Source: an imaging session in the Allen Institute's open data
# A visual cortex that sees the change, in a mouse that brakes before it licks

Judged by her rewards, this mouse could not tell when a grating changed. She licked in time on 9% of changes, about as often as when nothing had changed. Her legs say otherwise. She ran almost without pause, and on four changes out of five she braked, starting within about 150 ms. The lick often followed, a few tenths of a second too late to be paid.

Her primary visual cortex (V1) signalled the change just ahead of the brake, and that early signal was as clear when she ran on. The brake was in turn followed by a half-second lull in V1. Among the cells it quietened was an unexpected group, which fire in the blank gaps between flashes and report which grating has just gone.

## The circuit and the experiment

V1 receives the eye's signals through the thalamus, mainly in layer 4, and passes them up to layers 2 and 3. Layer 1, at the surface, holds a sparse population of inhibitory neurons among fibres arriving from other brain regions.

The mouse was a 20-week-old female carrying a fast calcium indicator, jGCaMP8s, confined to the cell bodies of both excitatory and inhibitory neurons. Eight planes, each 400 µm wide and from 39 to 310 µm deep, were imaged about 9.5 times a second. They held 3,903 neurons once likely duplicates were set aside. The top plane is taken as layer 1, though it may graze layer 2. Activity is given as the percentage rise in fluorescence above a cell's baseline.

The session belongs to an early stage of training in change detection. For an hour, a stationary grating flashed for 250 ms every 750 ms, with grey in between. After a run of repeats it turned by 90°, and a lick between 150 and 750 ms later earned water. Licking early postponed the change. There were 4,797 flashes and 234 scored changes. There were four gratings: two vertical and two horizontal by the usual display convention, each pair apparently differing by a swap of light and dark bars. Five minutes of grey screen came before and after the task, and a film closed the session.

All measurements below come from this one session. Results from other work and guesses are marked as such.

## 1. The legs report the change and the tongue is late

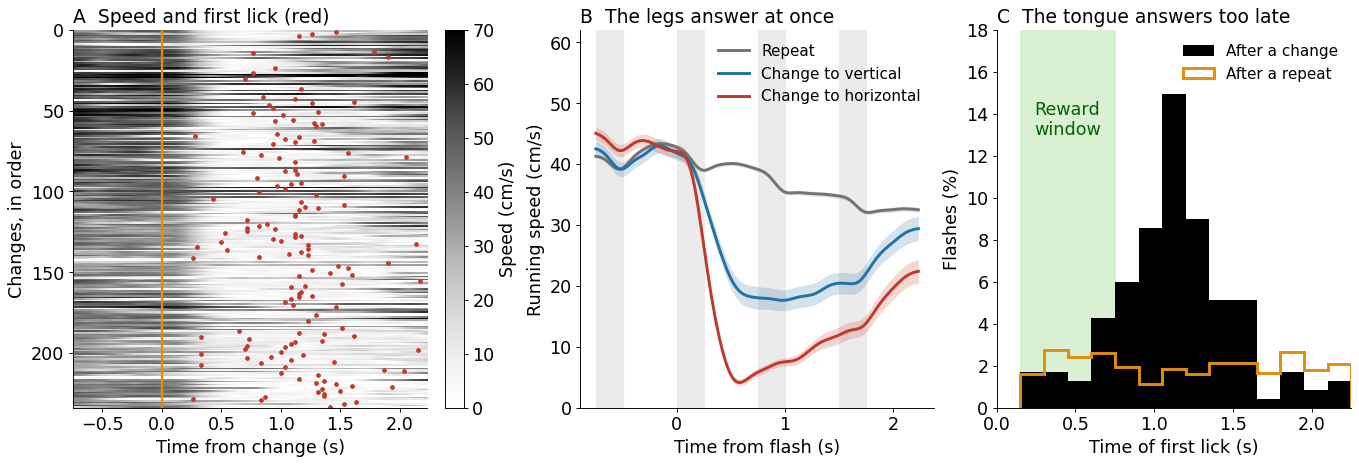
The mouse was moving for about 95% of the task, at a median of 32 cm/s. Call it a brake when a running mouse loses at least half her speed by the end of the gap that follows a flash. She braked on 168 of the 212 changes that found her running (79%), and on 13% of repeats. On those changes, mean speed fell from 42 to 12 cm/s. The slowing began 130 to 150 ms after the new grating appeared, and a typical brake had halved her speed by 320 ms.

Licks within the reward window followed 9% of changes and 9% of repeats (and one of the 33 sham changes that the task scored). In the next 750 ms, however, first licks followed 44% of changes and still only 9% of repeats. The median lick came at 1.13 s. Of the 201 scored misses that found her running, 157 contained a brake.

She seems to have needed to slow down in order to lick. Even licks far from any change were preceded by a fall from 35 cm/s one second earlier to 9 cm/s at the lick. Her 21 rewarded responses came mostly when she was already slow: 19 cm/s at the change, against 42 cm/s for misses.

Braking was present throughout, on 73% of changes in the first quarter hour and 74% in the last. Licking within 2.25 s of a change rose from 38% to 84% over the same time. Licking after repeats also doubled, so this may be a growing readiness to lick rather than learning. The brake may be a learned preparation to drink or an innate pause at something new. One session cannot separate the two.

## 2. Each flash arrives in two waves, and the middle depths lead

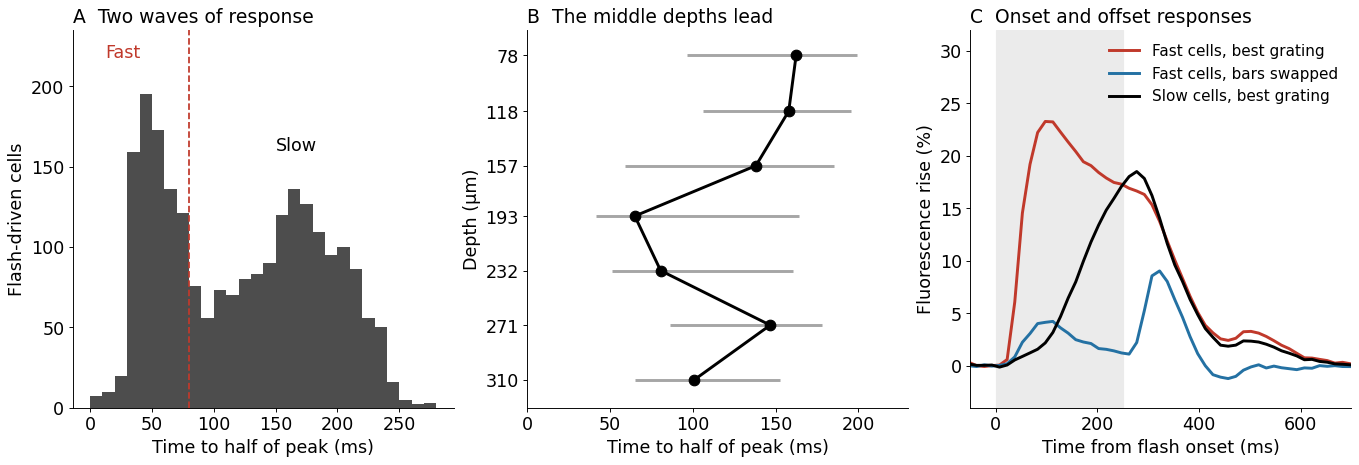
At least one grating reliably drove 2,260 cells (58%). Their share rose from 18% in layer 1 to 79% at 232 and 271 µm. The rest were far from blind: more than half of the cells with no clear response to flashes or gaps responded repeatably, if weakly, to the film.

The driven cells fell into two overlapping groups. Fast cells, 36% of them, reached half their peak within 80 ms, typically at 51 ms. Slow cells, 51%, took more than 120 ms, typically 176 ms, and on average were still climbing when the flash ended. Timing was a stable trait of each cell, correlating at 0.91 between separate halves of the trials.

The order followed depth, though not in a straight line. Median times were 65 ms at 193 µm and 81 ms at 232 µm, against about 160 ms at 78 and 118 µm. The plane at 271 µm was slow again (147 ms), and the deepest was intermediate (101 ms). The middle depths led among both weak and strong responders, so response size does not explain the order.

Both groups cared where the bars lay. Cells preferring a horizontal grating rose by about 20% to it and not at all to its swapped twin; those preferring a vertical one gave about 6% to the twin. But 35% of fast cells fired when the twin switched *off*, against 5% of slow cells. This is the textbook behaviour of a simple cell, whose receptive field has separate light and dark zones: removing a dark bar acts like adding a light one.

The likely mechanism is direct thalamic drive for the first wave and slower build-up within cortex for the second. A depth of 200 µm is shallow for layer 4, so the fast band may be deep layer 3, or the nominal depths may understate the true position. The slow plane at 271 µm fits no simple relay and remains unexplained.

## 3. One cell in six fires in the gap

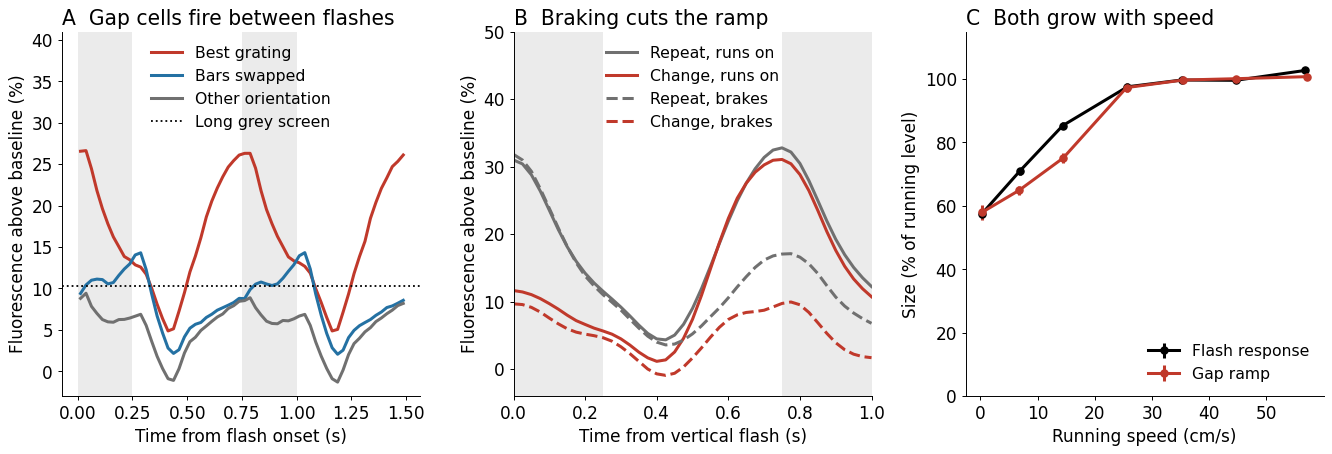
The end of each flash brought a brief hush. About 160 ms after the grating vanished, the population's inferred spiking fell to roughly 30% of its rate on a steady grey screen. At the height of the flash it had been about 150%.

Out of that trough rose 625 cells (16%), climbing through the gap until the next flash cut them off. These gap cells made up 24% of neurons at 232 µm and below, and 10% at 157 µm and above. About half also responded to the flash of some grating.

They were selective, and two thirds ramped after only one of the four gratings. On trials not used to pick that grating, they reached 24% at the end of its gap. After its swapped twin, or after the other orientation, they reached 8%. Their level on a long grey screen was 10%, so the ramp overshoots rest and is more than a recovery from suppression. The preference held through all four quarters of the hour, and the tissue around the cells showed only 3% of it.

Ramps before a regular stimulus invite the idea of prediction. In other work on this task, inhibitory VIP neurons ramp when a familiar image is omitted (eLife 2020, PMC7043888). Another study found ramps in naive mice and attributed them to relaxation from the previous stimulus (Science Advances 2026, PMC13496207).

The evidence here favours an aftereffect, because the ramp needed no run of repeats, though an expectation formed from one flash is not excluded. On the 25 changes through which the mouse kept running, all to vertical gratings, the very first flash produced a full ramp: 31%, against 32% for repeats. After the last flash of the task, the cells preferring that grating stayed high until about 2 s, well past the moment when the next flash was due. That happened only once, and she was speeding up at the time.

My guess is that each flash leaves a faint negative afterimage, or a rebound from inhibition, which these cells amplify. The support is thin. The real swapped grating held them above the other orientation (12% against 6%), but barely above their level on grey. An afterimage could outdo the real pattern if they prefer faint contrast. Many layer 2/3 neurons do (eLife 2020, PMC7591255), although gap cells were commonest deeper down. Contrast was not varied here, and this session does not show which gap cells are inhibitory.

## 4. The brake is followed by a lull in V1

Averaged over all changes, the cortex seems to tell a neat story. After the first flash of a new grating, the gap cells' preference for it over its twin is only a quarter of its usual size. It returns to 72% after the second flash and 82% after the third. Cells driven by the new grating also dip on its second flash, to 66% of their usual level, and then recover. This looks like a circuit discarding an old expectation and building a new one.

Much of it is tied to the brake. When she ran through a change, the ramp was intact and the second flash gave 104% of the usual response. When she braked, the second flash gave 55%. Speed mattered during ordinary repeats too. Below 10 cm/s, flash responses were 68% of their running size and gap ramps were 63%. Both levelled off above about 25 cm/s. Running is well known to raise visual responses in mouse V1, and the ramp follows much the same rule.

Speed is not the whole explanation. Hard brakes on ordinary repeats, with nearly the same speed profile, halved the ramp after vertical gratings, to 17%. Hard brakes after a change cut it further, to 9%. Speed history accounted for only about half of the missing gap signal and about 60% of the second-flash dip. The remainder may reflect a shift in arousal, an eye movement, or inhibition recruited by the change. No eye measurements were available to decide.

Whatever its cause, the lull falls between the brake and the late lick. From about 0.55 to 1.05 s after a braked change, the population's fluorescence signal was about 40% of its usual level, in a fall shared by gap cells and flash-driven cells. It was as deep when no lick followed, so it goes with stopping rather than with licking.

## 5. Layer 1 favours changes

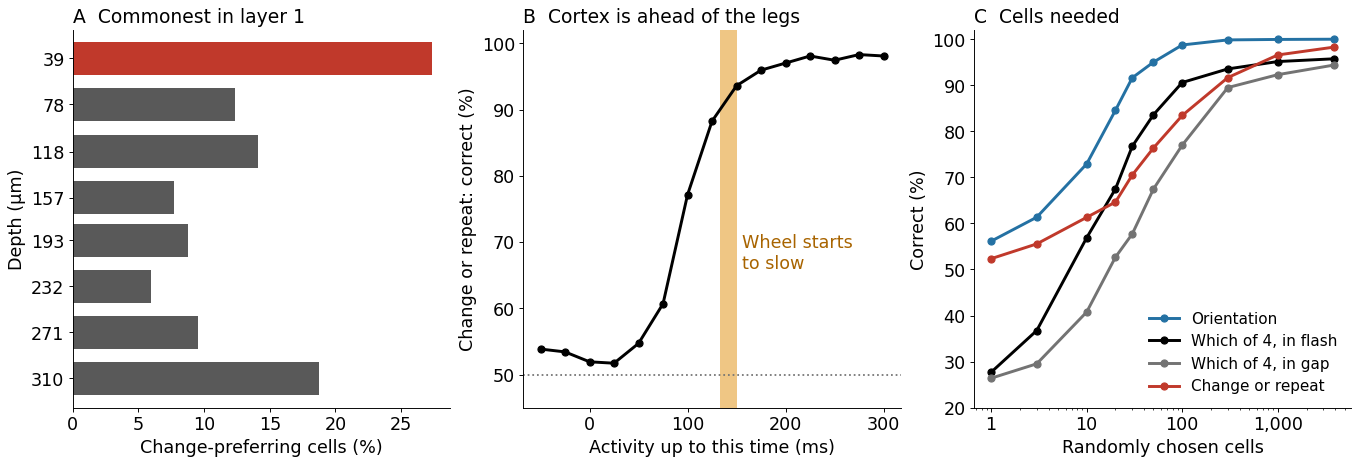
With the mouse running beforehand, a change raised mean fluorescence 28% more than a repeat of the same grating did. In inferred spikes, which discount the glow left by earlier flashes, the excess was 60%.

By a strict test, 429 cells (11%) responded more to a change than to repeats of either the old or the new grating. The same test on the flash before the change found none. Most of these cells (63%) favoured changes in both directions.

They were commonest at the surface, where 29 of the 106 layer 1 cells (27%) qualified. The share was 6 to 10% between 157 and 271 µm, and rose again to 19% at 310 µm. Layer 1 cells varied less from flash to flash, which helped them qualify; counted by size of effect, the top and bottom planes were about level. Late in the flash, however, layer 1 as a whole was 2.6 times as active for a change as for a repeat, while the plane at 232 µm showed no difference. The layer least often driven by repeated gratings thus gained most, in proportion, from a change.

These cells were not simply reporting the brake. Cells picked out on braking trials also answered the changes she ran through, reaching 17%. They reached 7% on ordinary repeats and 10% on repeats with a hard brake. The layer 1 excess began about 60 ms after the change, as in the other planes, and kept growing while that at 193 and 232 µm faded. It was as large when she ran on, so it is not enough to cause either the brake or the lull.

The general excess probably comes from adaptation, since a new orientation uses inputs that have had a rest. Layer 1 neurons are known to be inhibitory and to sit among top-down inputs (Neuron 2018, PMC6226614). They may receive a broadcast signal that something has happened, or may simply adapt more than other cells. Both ideas are guesses.

## 6. V1 signals the change ahead of the legs, whether or not she brakes

A weighted sum of all the cells told a change from the preceding repeat on 77% of unseen flashes using activity up to 100 ms. It reached 88% by 125 ms and 94% by 150 ms. The information was therefore present a few tens of milliseconds before the wheel began to slow. Muscles must act before the wheel does, so the true lead is shorter.

The strength of that early signal did not predict what she did. She braked on 97% of changes to horizontal and only 62% of changes to vertical, yet V1 identified 91% of each by about 150 ms. Among changes to vertical, it identified 91% of those followed by a brake and 90% of the rest. The signal grew stronger on braking trials only at about 250 ms, with the brake under way. Her bias toward horizontal gratings is not explained by a clearer early signal in this patch of cortex.

There were weak links to choice. On repeats that provoked a false brake, early activity looked slightly more like a change, scoring 0.56 on a scale where 0.5 is chance and 1 is perfect separation. Activity in the 750 ms before a vertical change predicted the brake at 0.67, with a busier cortex preceding failures to stop. These were among several comparisons and are tentative.

No clear lick command appeared. Just before licks far from any change, V1 activity differed from that in similar slowdowns without a lick (0.81). But it already differed two seconds earlier (0.70), and small differences in speed alone gave 0.67 or more. Slow shifts of state and posture could account for this.

The simplest reading is that V1 supplies the evidence and another structure sets the threshold for stopping. The superior colliculus, a midbrain centre that receives direct input from V1 (Frontiers in Neuroanatomy 2023, PMC10667433), is one candidate. It also has its own input from the retina, so the brake might not need V1 at all.

## 7. Tens of cells give the grating and hundreds give the change

Thirty randomly chosen cells gave the orientation of a single flash with 92% accuracy, and 100 cells gave 99%. Naming which of the four gratings was showing took 100 cells for 91%. Telling a change from a repeat was costlier: 100 cells gave 83%, 300 gave 92%, and the whole population gave 98%. Running speed was also widely shared, and a readout from 100 cells tracked it with a correlation of 0.76.

The grating could still be named at the end of the grey gap, with 90% accuracy from 300 cells. Lingering calcium contributes to this, but inferred spikes from the whole population still gave 91%. The old pattern is therefore represented at the moment the new one arrives. Whether the brain uses it for the comparison is unknown.

Even with every cell, naming the grating during the flash stalled at 96%, and the errors were all of one kind. The two horizontal gratings were never confused in 1,000 flashes, while the two vertical ones were confused on 8.5%. The errors came in runs, and were about four times as common when she was nearly still as when she ran fast. Sideways shifts of gaze would do this, because they move vertical bars across receptive fields and leave horizontal bars in place. That explanation is untested here.

## What the session adds up to

In this partly trained mouse, the visual part of the task is already solved. The middle depths register the bars within about 50 to 80 ms, the population marks a change by about 125 ms, and the legs respond moments later. What seems to fail is getting from a run to a lick within 750 ms. Because she brakes on most changes, much of what V1 does over the next second is bound up with her own response, including a good part of a pattern that would otherwise pass for the rebuilding of a prediction.

